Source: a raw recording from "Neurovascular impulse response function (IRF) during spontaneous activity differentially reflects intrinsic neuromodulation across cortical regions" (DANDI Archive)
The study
The authors use widefield imaging of dorsal cortex in awake, head-fixed mice to ask whether the coupling between spontaneous neuronal activity and haemodynamics depends on neuromodulators. Pupil, whisking and body movement track arousal.

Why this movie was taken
It is one of many resting-state recordings, not chosen for what it shows, and may be uneventful. Female Thy1-jRGECO1a mouse, windows over both hemispheres, anterior up (the picture may be rotated or mirrored). Left: population neuronal calcium (jRGECO1a, -4.5 to +9.0% dF/F). Middle: norepinephrine (GRAB-NE, -3.0 to +4.6% dF/F). Right: total haemoglobin, i.e. blood volume (-2.4 to +3.3 uM). All show the same field as change from each pixel's clip median; brighter is more. 181 frames, 0.3 s apart, 54 s, from a 10 Hz recording. No stimulus. Pupil is mostly 26-32% of eye diameter, 35% in the first 2 s, and above that range at 30-38 s (maximum 43%, 34-36 s); body movement is highest at 32-34 s (9.4 mV, median 3.0). Limits: single cells are not resolved; every second middle and right frame is interpolated; vessel artefacts may remain in fluorescence; motion and bleaching were not corrected for this clip; spatial scale not recorded.

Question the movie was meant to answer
How do calcium, norepinephrine and blood volume vary over the cortex during spontaneous activity, and how do they relate to each other and to arousal?

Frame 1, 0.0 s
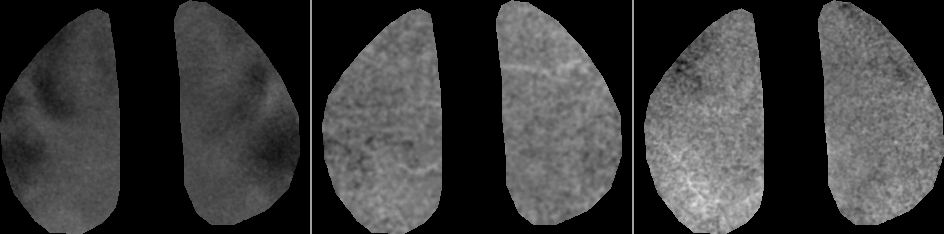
The dorsal cortex of an awake mouse is running on its own spontaneous activity, seen as three linked signals. jRGECO1a, under the Thy1 promoter mainly in pyramidal neurons, reports their pooled calcium. GRAB-NE reports extracellular norepinephrine, released by widely branching locus coeruleus axons as arousal changes. Total haemoglobin reports blood volume: active neurons and astrocytes normally dilate arterioles over a second or so, while norepinephrine can constrict vessels directly and also alter neuronal firing. The recording asks how these influences combine as arousal drifts.

At this moment, the calcium is regionally patterned: lateral patches in both hemispheres sit below their own median, while medial cortex is nearer baseline. The near-mirror arrangement suggests matched areas, probably somatosensory, quieting together through callosal or shared thalamic input. Norepinephrine is comparatively even, with no regional surge, although the pupil is slightly wider than its usual range; the thin lines there are probably vessel artefacts. Blood volume follows a different map, higher in posterior cortex of one hemisphere, where a branching surface vessel stands out in the close-up, and lower in its anterolateral cortex. That vessel is probably filled or dilated by earlier activity, but a single frame cannot show the lag or its cause.

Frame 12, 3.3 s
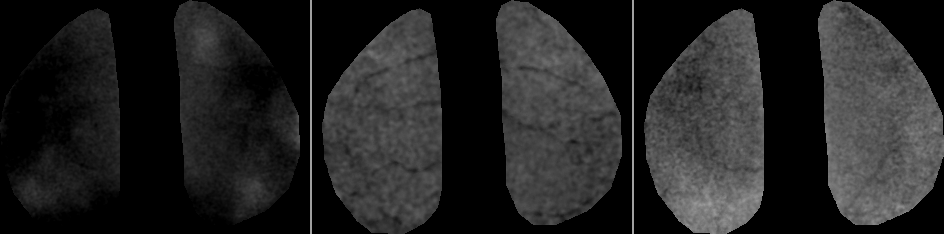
The cortex swings from a shared burst of activity into widespread quiet within about three seconds. Pyramidal calcium rises at 0.6 s in mid-lateral patches and posterior cortex of both hemispheres. Smaller lateral patches then flare one after another, roughly but not exactly mirrored. Anterolateral calcium drops by 2.7 s, and by 3.3 s most of the cortex is well below its median (about 3–4% below on average), with only faint posterior and frontal patches remaining. A fall this broad and bilateral probably reflects synchronized withdrawal of excitation, as in quiet wakefulness.

Blood volume was already raised at 0.0 s and gains only about 0.2–0.3 µM by 1.2 s, more in frontal and anterolateral tissue than in the posterior cortex that had just fired. It then falls by roughly 1 µM or more by 2.4 s before partly recovering at 3.3 s. This small, poorly matched rise gives little support for local neurovascular coupling; a shared vascular cycle fits as well.

GRAB-NE dips at 0.6–1.2 s, recovers, and is lower again at 3.3 s. Its dark branching vessels suggest residual haemoglobin absorption or movement, so real norepinephrine loss is uncertain, though the pupil does narrow after the first 2 s.

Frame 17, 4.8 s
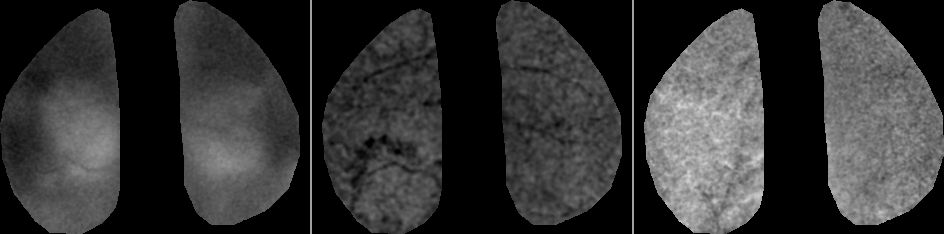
Pyramidal networks come out of the shared quiet within about 1.5 s, and activity re-forms in a different place. Calcium first recovers posteriorly, with a brief lateral streak in one hemisphere at 3.9 s. It then builds into a focus beside the midline at 4.5 s and broad, near-mirrored mid-posterior medial patches by 4.8 s, while the lateral areas stay low. This probably reflects recruitment of medial parietal and neighbouring somatosensory cortex through callosal or shared thalamic input.

Blood volume drops slightly by 4.2 s, then rises by 4.8 s, about a second after calcium began recovering. That delay suits arteriole dilation, and tissue is fullest near the active medial patches. The rise is about 1.2 µM in one hemisphere but 0.5 µM in the other, which is similarly active, so local calcium alone does not set its size. Body movement is also above its median at 4–6 s; in awake mice small body movements drive much of the spontaneous blood signal (PMC8802326), so a movement-linked dilation probably contributes.

GRAB-NE rises at 4.2 s and falls at 4.8 s, darkest around vessels in the filling hemisphere, so haemoglobin absorption or movement is likelier than norepinephrine loss. The earlier dips may be similar flicker.

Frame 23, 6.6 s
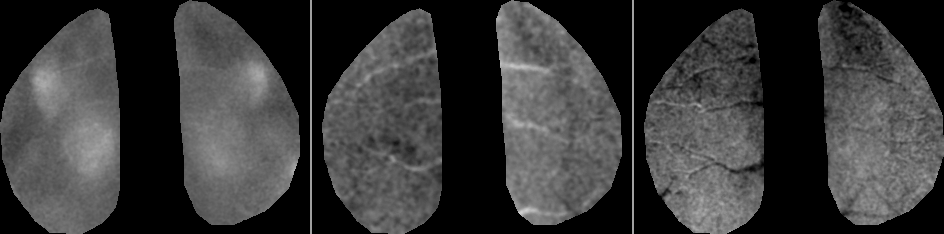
Blood volume completes a fill-and-drain cycle as the medial activity that preceded it ends and new foci appear. Pyramidal calcium shifts toward lateral and anterior cortex at 5.1 s, then flattens by 5.4 s. Matching anterolateral foci, probably sensorimotor, light up at 6.6 s alongside renewed medial-posterior activity. The recurring mirror symmetry again suggests callosal or shared thalamic drive.

Haemoglobin peaks at 5.4 s in both hemispheres (about 1.4 and 0.9 µM), fullest in the medial tissue that had been active and along branching surface vessels, probably dilating arteries. It then drains from anterior cortex first, while posterior tissue stays fuller. Body movement remains above its median, so the shared part of this cycle may be movement-linked. By 6.6 s vessel segments near the midline have turned dark while lateral segments remain bright; veins emptying toward the sinus could do this, but so could movement.

GRAB-NE is lowest at that blood-volume peak and rebounds by 6.0 s, suggesting residual haemoglobin absorption. A posterior patch stays brighter than the dark vessels ringing it at the peak and evens out by 6.0 s, so the two tissues probably differ optically rather than in norepinephrine. Norepinephrine-driven constriction is possible, but the pupil gives no clear support.

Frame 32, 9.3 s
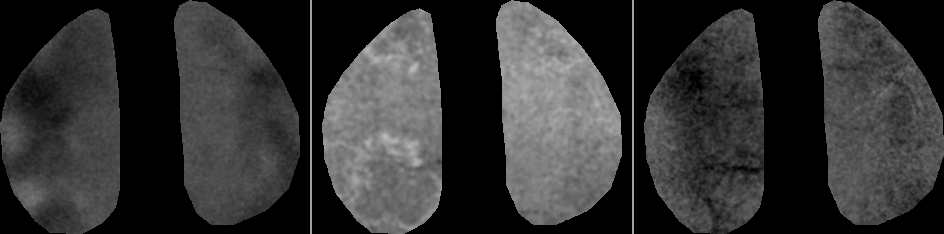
The medial cortex goes quiet and its blood volume drains, while activity shifts to the lateral margin. Pyramidal calcium spreads over medial-posterior cortex of both hemispheres at 6.9–7.2 s, then fades by 7.5 s. Both lateral margins, probably somatosensory, flare at 8.1 s, one of them strongly, and fall by 8.7 s; one margin is active alone at 9.0 s, showing that bilateral coupling is loose.

Blood volume rises briefly at 7.2 s and then drains. The medial-posterior patch of one hemisphere is still fuller than its surroundings at 7.8 s, after its calcium has faded, and empties by 8.4 s. At 9.0 s the margin that flared at 8.1 s stays fuller than the rest of its hemisphere. This spatial match, at a lag near 1 s, supports local neurovascular coupling on top of a shared drain. Posterior vessels stay low from 8.4 s, suggesting real emptying or constriction. The dark midline segments of 6.6 s had gone by 7.2 s, while movement was still raised, so a brief venous emptying or movement could each explain them.

GRAB-NE rises as haemoglobin falls, with its brightest patches near the drained vessels. Reduced absorption probably contributes; norepinephrine-driven constriction remains possible, but the pupil shows no arousal surge.

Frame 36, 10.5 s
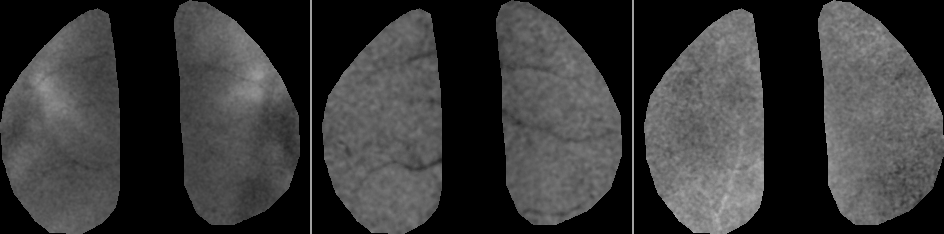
Pyramidal networks fire a brief, cortex-wide burst, and the drained vessels then refill. Calcium rises at 9.6 s across frontal-medial and posterior cortex of both hemispheres, sparing mid-lateral strips. By 9.9 s it has collapsed, and the lateral foci have become troughs. Anterolateral foci, probably sensorimotor, follow: stronger in one hemisphere at 10.2 s, then clear in both by 10.5 s.

Haemoglobin is lowest during the burst and about 1–1.5 µM higher at the next sample, 10.2 s. The timing suits a response to the burst, but the place does not clearly: the largest refill in one hemisphere is in the anterolateral tissue that had been emptiest, not in the tissue that fired. A shared vascular cycle rebounding from its low point is therefore at least as likely as local coupling. The posterior branching vessel, dark at 9.3 s, is bright by 10.5 s, so its emptying was reversible, probably by constriction then dilation.

GRAB-NE falls as blood returns: bright perivascular patches vanish and vessels darken. This repeated inversion again favours haemoglobin absorption over norepinephrine loss, with no pupil surge.

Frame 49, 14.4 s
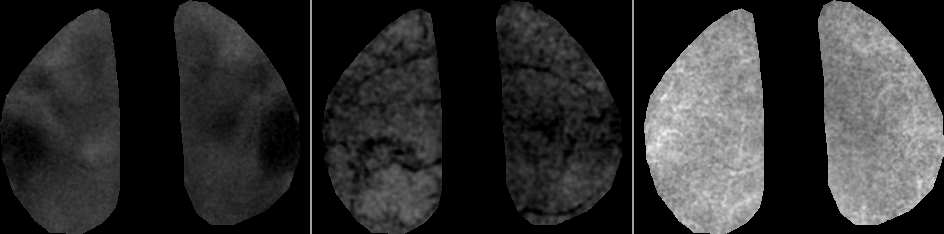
Pyramidal activity concentrates at the lateral margins, and the cortex fills with blood after each of two episodes. Calcium rises first at one margin at 11.1 s and in both by 11.7 s, probably lateral somatosensory cortex. The hemispheres then diverge: one has a broad central trough at 13.2 s, the other falls deeply at 13.5 s, and by 13.8 s posterior cortex has gone quiet on both sides while one margin flares strongly; both margins are troughs by 14.4 s.

Haemoglobin is low at 12.0 and 13.8 s and raised at 12.6 and 14.4 s, about 0.6–0.9 s after the flares. At 14.4 s tissue and vessels beside the margin that flared hardest are fullest, supporting local dilation there. Filling across quieter tissue, including the other hemisphere, points to a shared component; body movement rises above its median from 14 s and may drive it, and undersampled breathing could add to the rhythm.

GRAB-NE falls sharply at 14.4 s, most in one hemisphere and less in the other's posterior cortex. Haemoglobin is more even, and its 12.6 s rise brought only a slight dip in one hemisphere and none in the other, so absorption alone fits less well. Movement or genuine norepinephrine loss remains possible.

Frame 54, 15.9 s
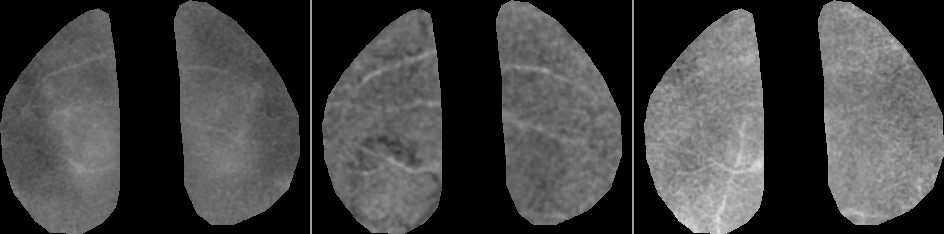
Pyramidal activity moves from the lateral margins to medial cortex while blood volume passes its peak and begins to drain from lateral and anterior territory. Calcium briefly returns at one margin at 15.0 s, then in an anterolateral focus of the other hemisphere at 15.3 s. Near-mirrored medial-posterior patches appear by 15.6 s and soften by 15.9 s, again probably through callosal or shared thalamic drive.

Haemoglobin keeps rising to a bilateral peak at 15.0 s, about 1.8 and 1.3 µM, then falls, leaving anterolateral cortex of one hemisphere emptiest. Cortical calcium is low throughout the final rise, so the preceding margin flare is the nearest neural cause, and raised body movement at 14–16 s probably contributes. The posterior branching vessel fills by 15.0 s, before the medial calcium patches, so they cannot have caused the filling's onset. Delayed venous outflow or a response to earlier activity is possible.

GRAB-NE recovers broadly by 15.9 s as its vessels turn from dark to bright. The posterior vessel is bright in GRAB-NE while still full of haemoglobin, which simple absorption does not predict. Similar lines in jRGECO1a suggest movement or imperfect haemodynamic correction, perhaps involving oxygenation. A norepinephrine rise remains possible beneath this, without a pupil surge.

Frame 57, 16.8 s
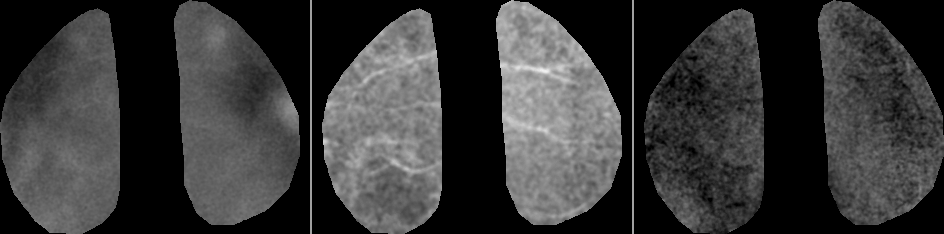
The cortex drains of blood almost everywhere within 0.9 s, even as pyramidal activity moves outward. Calcium leaves the medial-posterior patches by 16.2 s, appearing mid-laterally in one hemisphere and at the lateral margin of the other. By 16.5 s the first focus gives way to a posterolateral one, which then fades, while the opposite margin stays active and a small frontal focus joins it at 16.8 s. Both anterolateral areas become troughs.

Haemoglobin falls first laterally and anteriorly. The recently active medial-posterior patch holds blood longest, supporting local coupling within a shared constriction or passive recoil. The posterior branching vessel loses its contrast by 16.5 s, and parts are dark by 16.8 s. The newer foci have had little time to refill their tissue.

GRAB-NE rises broadly, as reduced absorption predicts. It rises most in the less-drained hemisphere, but that hemisphere had also dipped most at 14.4 s. Posterior cortex of the other hemisphere dims inside a brighter rim, the reverse of its pattern when blood peaked at 15.0 s. That patch therefore follows blood volume, which argues for uneven haemodynamic correction rather than local norepinephrine change. With no pupil surge, norepinephrine release is unproven.

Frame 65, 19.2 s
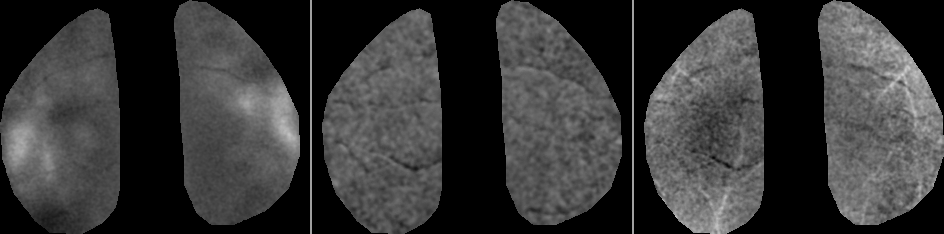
Blood begins to re-enter the cortex, first along lateral surface vessels, while pyramidal activity builds at both lateral margins. Calcium is nearly flat at 17.1 s, flares at one margin at 18.0 s and joins the other by 18.3 s. The first margin drops out at 18.6 s, then activity becomes strongest anterolaterally in both hemispheres by 18.9 s and spreads inward by 19.2 s. The staggered start suggests loosely coupled lateral somatosensory areas.

Branching anterolateral vessels already stand out at 17.7 s, before the main flare, so earlier activity or a shared vascular rhythm probably began their dilation. Tissue blood stays low to 18.6 s and has only returned to about its median by 19.2 s, ahead in the active lateral and anterolateral territory and behind in the comparatively quiet centre of one hemisphere. This pattern supports local coupling layered on a shared component.

GRAB-NE fades to 18.0 s, rebounds at 18.6 s while blood dips slightly, and drops again at 19.2 s as the tissue starts to refill. Opposition to blood volume favours residual absorption, although these swings are large for so small a blood change. A posterior vessel darkens while haemoglobin there is also low, so absorption alone fails; movement or oxygenation may contribute.

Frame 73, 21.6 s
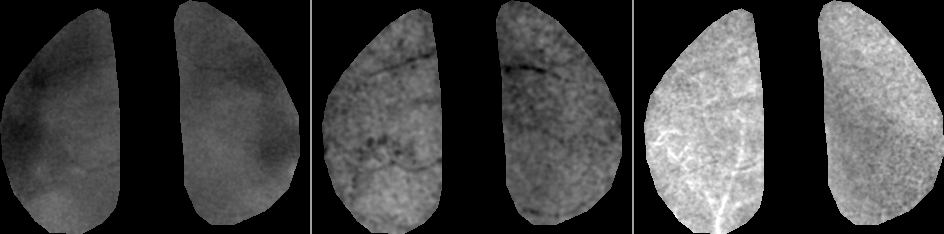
Anterolateral activity is answered by local filling, and then an unusually strong lateral burst is followed by a filling of almost the whole cortex. Calcium moves inward and forward at 19.5 s, then fades by 20.1 s. One lateral margin, probably somatosensory, flares at 20.4 s while most of the other hemisphere is low; the opposite margin and frontal-medial cortex join by 20.7 s. Both margins are troughs by 21.3 s.

The anterolateral territory that was active at 18.9–19.2 s is fullest at 19.8 s, with branching arteries prominent in one hemisphere, and drains by 21.0 s. This is a good local match to neurovascular coupling at a lag just under 1 s. Blood then jumps by about 2.1 µM in the hemisphere of the strong margin and 1.3 µM in the other between 21.0 and 21.6 s. Fine vessels beside the focus stand out, but tissue fills almost equally far from it, including the formerly emptier centre. The burst may have helped trigger this filling, yet its spread requires a shared dilation.

GRAB-NE is lowest at 19.8 s, mostly in the hemisphere that is then fuller, as absorption predicts. It brightens faintly over the 20.4 s focus, possibly through jRGECO1a crosstalk or local release, and barely changes overall as blood jumps, so absorption alone is again insufficient.

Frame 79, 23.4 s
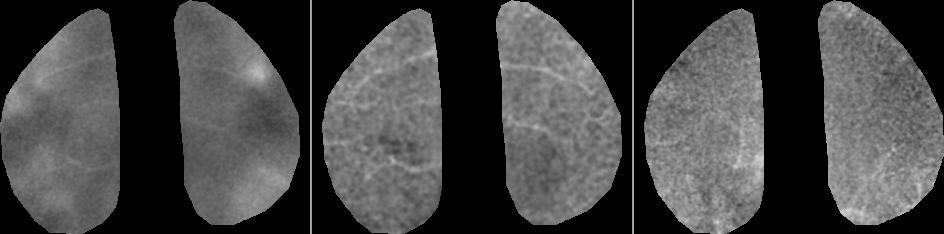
The broad blood-volume rise peaks and drains, while pyramidal activity restarts further forward. Haemoglobin peaks around 22.2 s, nearly 2 s after the 20.4 s flare, at about 2.3 µM in one hemisphere and 1.5 in the other. The fine lateral vessels fade by 22.5 s, while the posterior trunk and its branch near the midline stay full through 22.8 s. The trunk already stood out before this filling, so the order does not show blood passing from the lateral vessels into it; its identity as artery or vein is uncertain. Both hemispheres drain by 23.4 s.

Calcium rises in matching anterolateral foci, probably sensorimotor, at 21.9 s, spreads inward by 22.5–22.8 s and sharpens at 23.1 s. Blood nevertheless leaves that territory, including beside the persistent focus. Local calcium therefore does not set volume alone; passive recoil or shared constriction probably dominates here.

GRAB-NE dips around 22.2 s and rebounds as blood drains, as absorption predicts in direction. Yet in the fuller hemisphere it falls only about 0.6%, less than at the smaller blood peaks of 5.4 and 15.0 s. It falls more in the less-filled hemisphere and stays bright in very full posterior tissue, so movement, imperfect correction or real norepinephrine change may contribute.

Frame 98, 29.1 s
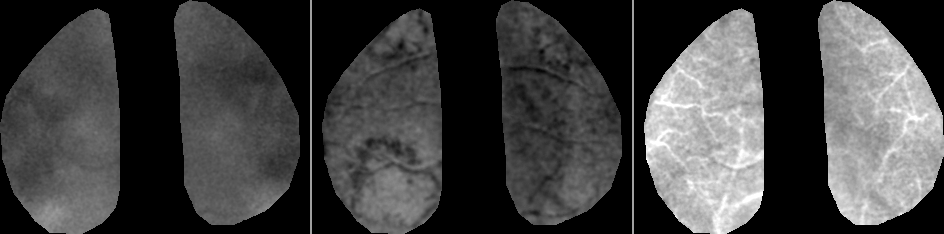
Arteries across both hemispheres probably dilate together, producing a broad, vivid filling within about 2 s of an intense bilateral burst. Pyramidal calcium peaks in anterolateral foci at 23.7 s and again at 25.2–25.8 s, and falls by 26.4 s. Both lateral margins, probably somatosensory, flare strongly at 27.6–27.9 s while posterior cortex drops to a deep trough. At 28.5 s activity flips to medial-posterior cortex of both hemispheres, and most cortex is quiet by 29.1 s. This rapid alternation suggests competing lateral and medial networks, perhaps with local inhibition.

Haemoglobin empties sharply at 24.0 s, hovers above its median around 25–26 s, dips again at 27.6 s, then surges by 28.8–29.1 s. Branches entering from the lateral edges look like middle cerebral artery territory, and lateral tissue fills earliest. The delay fits neurovascular coupling, but filling far beyond the margins requires a shared dilation. Body movement is above its median at 28–30 s and may drive it; the pupil is not yet wider.

GRAB-NE falls only after blood is already well raised, yet a posterior patch stays bright inside a dark rim, as at earlier blood peaks, so this contrast follows blood rather than release. At 25.2 and 26.4 s, similar haemoglobin in one hemisphere accompanies very different GRAB-NE. Movement, imperfect correction or real norepinephrine change must contribute.

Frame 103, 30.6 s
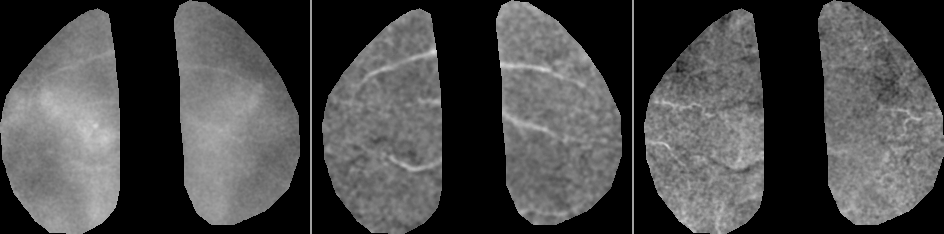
Blood volume peaks at 29.4 s and drains within about a second, then pyramidal networks switch on broadly as pupil widening begins. Haemoglobin leaves anterior and lateral tissue first. Small branches fade early, but the trunks entering from the lateral edges still stand out at 30.6 s, so feeding arteries probably stay dilated while the downstream bed empties. Passive recoil after the shared dilation, or early noradrenergic constriction, could explain this.

Calcium stays near its median to 29.7 s, apart from weak lateral and anterolateral foci, begins to climb at 30.0–30.3 s, and forms near-mirrored bands from anterolateral to medial cortex by 30.6 s. Body movement is above its median across this interval, so this may be the onset of arousal with movement; blood has had no time to respond.

GRAB-NE bottoms at the haemoglobin peak and recovers as blood leaves. The posterior patch and dark rim disappear too, making local norepinephrine release there less likely. Lines running toward the midline brighten by 29.7 s, also faintly in jRGECO1a, while blood remains high; these are probably veins receiving oxygenated blood, imperfectly corrected, or movement. A general norepinephrine rise is not yet separable.

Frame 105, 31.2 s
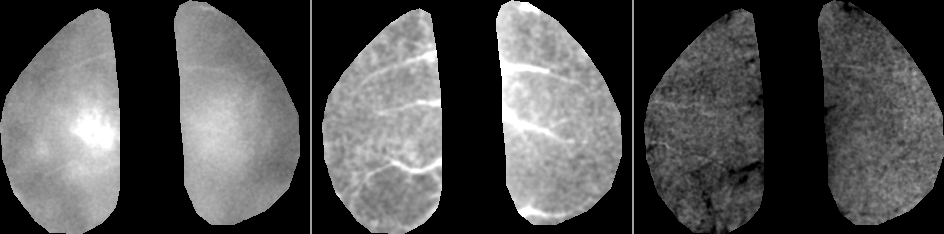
Arousal onset now probably reaches the neurons, the GRAB-NE signal and the vessels: pyramidal activity dips and then surges, GRAB-NE rises across both hemispheres, and the cortex empties of blood. Calcium weakens at 30.9 s, forming posterior troughs on both sides. By 31.2 s it rises broadly, with an intense focus beside the midline of one hemisphere and a more diffuse counterpart in the other, probably medial parietal or limb and trunk sensorimotor cortex engaged as the body moves.

GRAB-NE climbs by about 1.5% between 30.6 and 31.2 s and is strongest in the hemisphere with the weaker calcium focus, so jRGECO1a crosstalk cannot explain it. With the pupil widening, a norepinephrine rise is credible, though falling absorption must inflate it. Movement itself could also raise this fluorescence: in another mouse of this dataset, a mutant sensor that does not respond to norepinephrine brightened by about 2% when the animal moved and its pupil widened.

Haemoglobin falls steadily. Lateral arteries fade, while posterior trunks near the midline, probably veins, turn very dark. Noradrenergic constriction with passive venous emptying fits, but recoil from the 29.4 s peak or movement could contribute; the calcium surge is too recent to have refilled the tissue. Some bright GRAB-NE lines lack matching dark vessels, so oxygenation or movement still matters.

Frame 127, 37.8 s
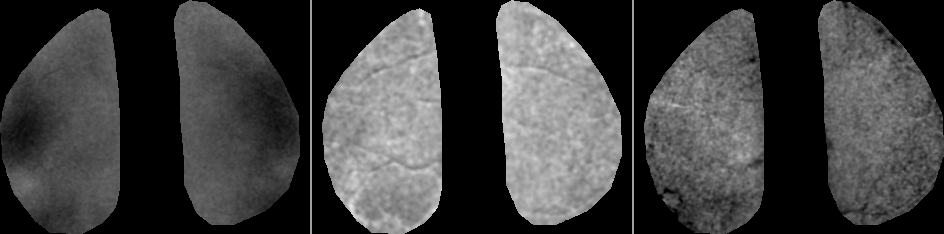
Arousal with movement now drives strong, matching pyramidal activity in both hemispheres, and local arteries answer it. Calcium dips at 31.8 s, surges at 32.4 s over central-medial cortex, probably limb and trunk sensorimotor, and stays high with fluctuations through 35.4 s. It subsides by 36.6 s as posterior cortex quiets; both lateral margins flare together at 36.9 s and are troughs by 37.8 s, probably as excitation withdraws.

Arterial branches from the lateral edges begin filling at 32.4 s, and vessels and tissue are fullest over the active territory at 34.2–34.8 s, which is the clearest neurovascular match so far. Averaged over each hemisphere this filling is modest, below the 22.2 and 29.4 s peaks, because anterior and posterior cortex stay emptier, perhaps through noradrenergic constriction that local dilation overcomes. Arteries have mostly faded by 36.9 s.

GRAB-NE stays about 2–3% above its median through 35.4 s despite this filling and remains moderate afterwards, so haemoglobin volume cannot explain it. Norepinephrine release is expected with this pupil change, but a mutant sensor that does not respond to norepinephrine rose by a similar amount during another mouse's arousal, so how much of this plateau is norepinephrine is unknown. Its bright midline-directed lines largely match vessels dark in haemoglobin at 32.4 s, probably veins.

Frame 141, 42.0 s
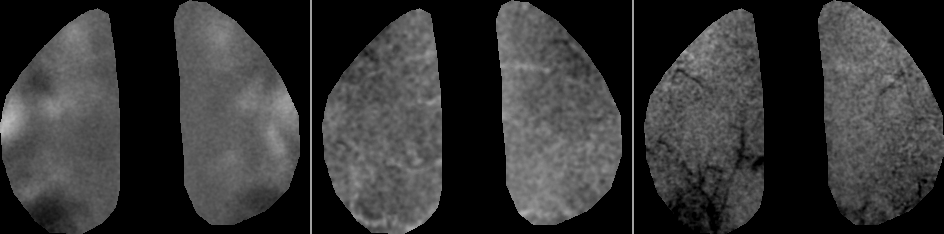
The cortex settles after arousal. GRAB-NE declines in steps, while a matched anterolateral burst produces its own local filling. GRAB-NE falls from about 2% to near its median between 37.8 and 42.0 s, with rebounds at 39.0 and 40.8 s, as the pupil returns to the upper end of its usual range. Haemoglobin is at or below its 37.8 s level for most of the decline, so blood volume does not explain it. Reuptake of norepinephrine and slow sensor unbinding could set it, but the mutant sensor's rise in another mouse also reversed within seconds of arousal, so the fall is not proof of clearance.

Pyramidal calcium recovers frontally and laterally by 38.4 s, unevenly between hemispheres. It then concentrates in near-mirrored anterolateral foci at 39.9–40.5 s, probably sensorimotor, while posterior areas go quiet. Blood enters that territory by 40.8 s and peaks near 41.4 s in both hemispheres, with arterial branches standing out; posterior cortex stays drained. This is strong bilateral evidence for local neurovascular coupling.

By 42.0 s those branches are dark, suggesting rapid recoil or movement. The anterolateral GRAB-NE dip at 41.4 s fits absorption, but the signal does not rebound there as blood drains, consistent with a falling underlying level.

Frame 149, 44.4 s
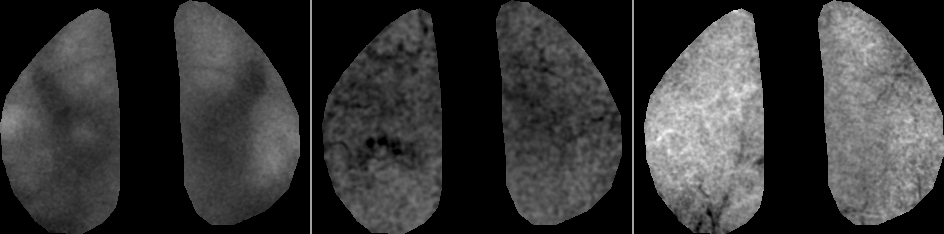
Pyramidal networks drop into deep shared quiet and then burst in both hemispheres, and arteries refill the tissue about a second later. Calcium forms lateral troughs at 42.3 s and falls almost everywhere by 42.9 s. At 43.2 s both lateral margins, probably somatosensory, flare with frontal-medial cortex, consistent with a synchronized down-to-up transition. Activity falls back by 43.8 s, and the margins flare again, more weakly, at 44.1 s.

Haemoglobin is lowest at 43.2 s, begins to rise by 43.8 s and is high at 44.4 s, most over the margins that fired. A lateral branch beside one focus turns from dark to bright, supporting local arterial dilation. Its sustained darkness beforehand favours real emptying over brief movement. The other hemisphere, similarly active, fills less, about 1.1 against 1.9 µM, and posterior trunks stay dark. Body movement rises above its median at 44–46 s and may add a shared component.

GRAB-NE is modestly raised at 43.8 s and falls by 1.5% at 44.4 s as blood fills, so absorption explains part. Yet it falls as far in the less-filled hemisphere, so imperfect correction, movement or lower norepinephrine may contribute. Dark midline-directed lines, some also dark in haemoglobin, suggest venous oxygenation changes or movement.

